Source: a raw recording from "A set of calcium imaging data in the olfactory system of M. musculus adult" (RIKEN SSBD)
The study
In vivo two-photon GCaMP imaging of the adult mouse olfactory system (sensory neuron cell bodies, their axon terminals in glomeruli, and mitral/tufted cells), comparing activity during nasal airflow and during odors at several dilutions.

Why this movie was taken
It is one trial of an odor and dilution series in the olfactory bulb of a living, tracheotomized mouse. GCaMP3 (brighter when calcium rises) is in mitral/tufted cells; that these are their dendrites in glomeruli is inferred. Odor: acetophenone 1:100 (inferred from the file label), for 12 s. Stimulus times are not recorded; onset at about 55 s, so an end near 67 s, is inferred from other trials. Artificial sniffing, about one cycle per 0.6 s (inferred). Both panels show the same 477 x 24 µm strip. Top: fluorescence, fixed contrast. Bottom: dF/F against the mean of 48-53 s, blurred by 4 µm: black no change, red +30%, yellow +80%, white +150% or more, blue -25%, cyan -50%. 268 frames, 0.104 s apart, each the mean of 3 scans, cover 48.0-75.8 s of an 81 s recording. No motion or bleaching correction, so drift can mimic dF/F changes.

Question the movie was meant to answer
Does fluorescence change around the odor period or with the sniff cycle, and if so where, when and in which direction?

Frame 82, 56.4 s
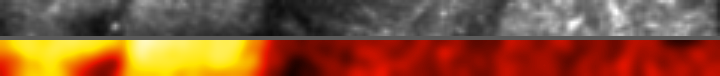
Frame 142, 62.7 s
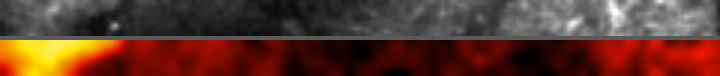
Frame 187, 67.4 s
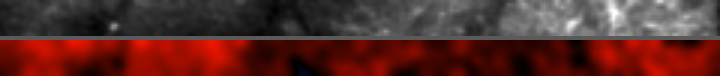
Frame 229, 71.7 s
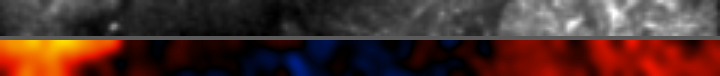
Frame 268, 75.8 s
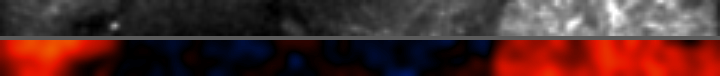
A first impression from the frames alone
The gap separates two response patterns: late group off and suppressed bright tufts restored, while the far end continues. Seen: before the gap (62-67 s) the late group is still partly raised, and the bright tufts beside the moderate neuropil dip below baseline with peaks of only about 5-8%. By 68.6 s those bright tufts already peak clearly higher, and the late group is falling to baseline and stays there. The far end pulses strongly in both periods. Inference: this could be a natural step from high to low odor concentration. The far end would hold the most sensitive receptor, the late group the least sensitive, and the bright tufts beside the moderate neuropil would be suppressed at high but not low concentration. Since the far end is active again when that suppression lifts, its activity alone is unlikely to be the suppressor.

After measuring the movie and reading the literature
After a strong odor, neighboring smell units diverge
In four of four trials in one mouse, when a 12-second odor apparently ended, one smell-relay region fell nearly silent for one sniff and then resumed, a second flared briefly and faded out, and a third that pulsed with plain air pulsed more strongly than before the odor; why is untested.

First, what is missing. The idea that the change at the gap is a step from high to low odor concentration needs weaker dilutions, blanks or an odor trace. None was available: every movie offered was acetophenone 1:100. Cause and mechanism are untested.

What is seen comes from four of four trials in one field: this one and three others. The gap follows odor onset by 12 s although onset varies by 0.7 s, so it very probably marks odor offset. The far end falls to 10-25% above baseline for one sniff, restarts by 0.7-0.8 s, and pulses at a mean of about 130% before slowly declining. The bright tufts keep pulsing through that beat, so airflow continued.

The late group does end near zero, but it first rises in the gap (63-91% against 29-54%). Late in the odor it pulses nearly opposite to the far end (155-187 degrees); afterwards its weak pulses are within 30 degrees of it, which scattered light could explain.

The bright tufts beside the moderate neuropil step up after offset: peaks go from 8/18/15/15% to 24/35/35/34% within three cycles. Two parts of the first reading fail. Their mean was clearly below baseline in only one of four trials, where drift may contribute. And none of the four simply returned to the pre-odor level: pulses were already at pre-odor size before the gap, then overshot it, and were still large when the excerpt ended.

Evidence on cause is mixed. For residual odor: the far end fades slowly while the late group is lost. Against a simple concentration step: the far end's missing beat, the late group's rise within it, and bright tufts that grow as the far end fades. The tufts' pulse timing moves back toward its pre-odor phase, but how far depends on a sniff period known only to about a thousandth of a second. That the far end alone is not the suppressor has weak support: the tufts change little in its silent beat and rise as it resumes, but only one pulse can be tested and one trial rose slightly.

Three-scan averaging and smoothing could blunt peaks but not create a step at the same offset in four trials. Axial focus change is not excluded, since the spot control failed; however, neighboring neuropil falls while the tufts rise.

The nearest paper opened, PMC11908152, reports mitral/tufted glomeruli that respond less at higher concentrations. Responses to odor offset or decrements are also known (PMC3578271; PMC6397952). What may be new is the ordered combination in one field. The source paper could not be read.

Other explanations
1) Post-odor rebound or persistent circuit activity without residual odor, about 30%. For: D1 overshoots pre-odor and keeps rising to the end; B has an off-like transient. Against: A's restart is large, sniff-locked and slow to fade. Untested.
2) Valve or tubing transient (one cleaner inhalation, then odor returns) as cause of the A gap, about 25%, compatible with either reading above. For: gap timed to onset + 12 s, 4 of 4. Against: B rises in the same cycle, unless that is an OFF response. Untested.
3) Slow recovery from adaptation of the airflow response in D1, within either reading. For: D1 declines through the odor and recovers after it. Against: overshoots pre-odor amplitude, 4 of 4.
4) Drift or focus. Drift peaks near 60-67 s and partly reverses in all four trials, like D1's slow mean: about 40% for trial 13's dip below baseline, about 5% for the step, which occurs within 3 cycles in 4 of 4 while C falls. Axial focus was not measurable.
5) Scatter from A into B: unlikely late in odor (near antiphase), but could explain B's weak in-phase pulses after the gap.

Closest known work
Nearest opened: PMC11908152 (passages). Same: two-photon mitral/tufted glomeruli, acetophenone among the odors, sensitive glomeruli often respond less at higher concentration, attributed to local and lateral inhibition. Differs: awake mice, separate concentrations during odor; the passages read give no offset sequence.
PMC6397952 (passages): mitral/tufted cells selective for rises or falls in concentration. Differs: spikes, not glomeruli.
PMC3578271 (passages): OFF and inhibited responses in juxtaglomerular neurons. Differs: cell type.
PMC8059884 (passages): diverse glutamate dynamics on mitral/tufted dendrites, including slow return after offset. Differs: no gap and restart in passages read.
PMC4672005 (passages): adaptation resembles dilution.
PMC3761593 (odor afterimage): not open; title only, in a reference list.
Left as possibly new: the ordered combination in one field at offset (gap and restart, near-antiphase neighbor rising in the gap, airflow-driven neighbor overshooting).

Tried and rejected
Airflow interruption as cause of the A gap: unlikely, since D1 and D2 pulse through it in 4 of 4. Drift as cause of the D1 step: unlikely (above). Bright spot as focus control: failed, too noisy, and it fell 15-36% after odor onset in the three trials printed, so axial focus change is not excluded. Dark strip between B and C as background: not clean, it rose 68-89% during odor and fell at offset. Phase fits inside the one-cycle gap: too short. First phase fit with a 0.6055 s period: replaced by 0.5987 s, with sensitivity tested. My earlier statement that D1 troughs were stable was wrong: they rise 5-7 points.
Processing: frames are means of 3 scans (0.104 s, about 6 per sniff), so peaks are undersampled, which adds beat noise but would not give a step aligned in four trials with different onsets. Display smoothing cannot create it. The excerpt stops at 75.8 s, so D1's return is unseen.

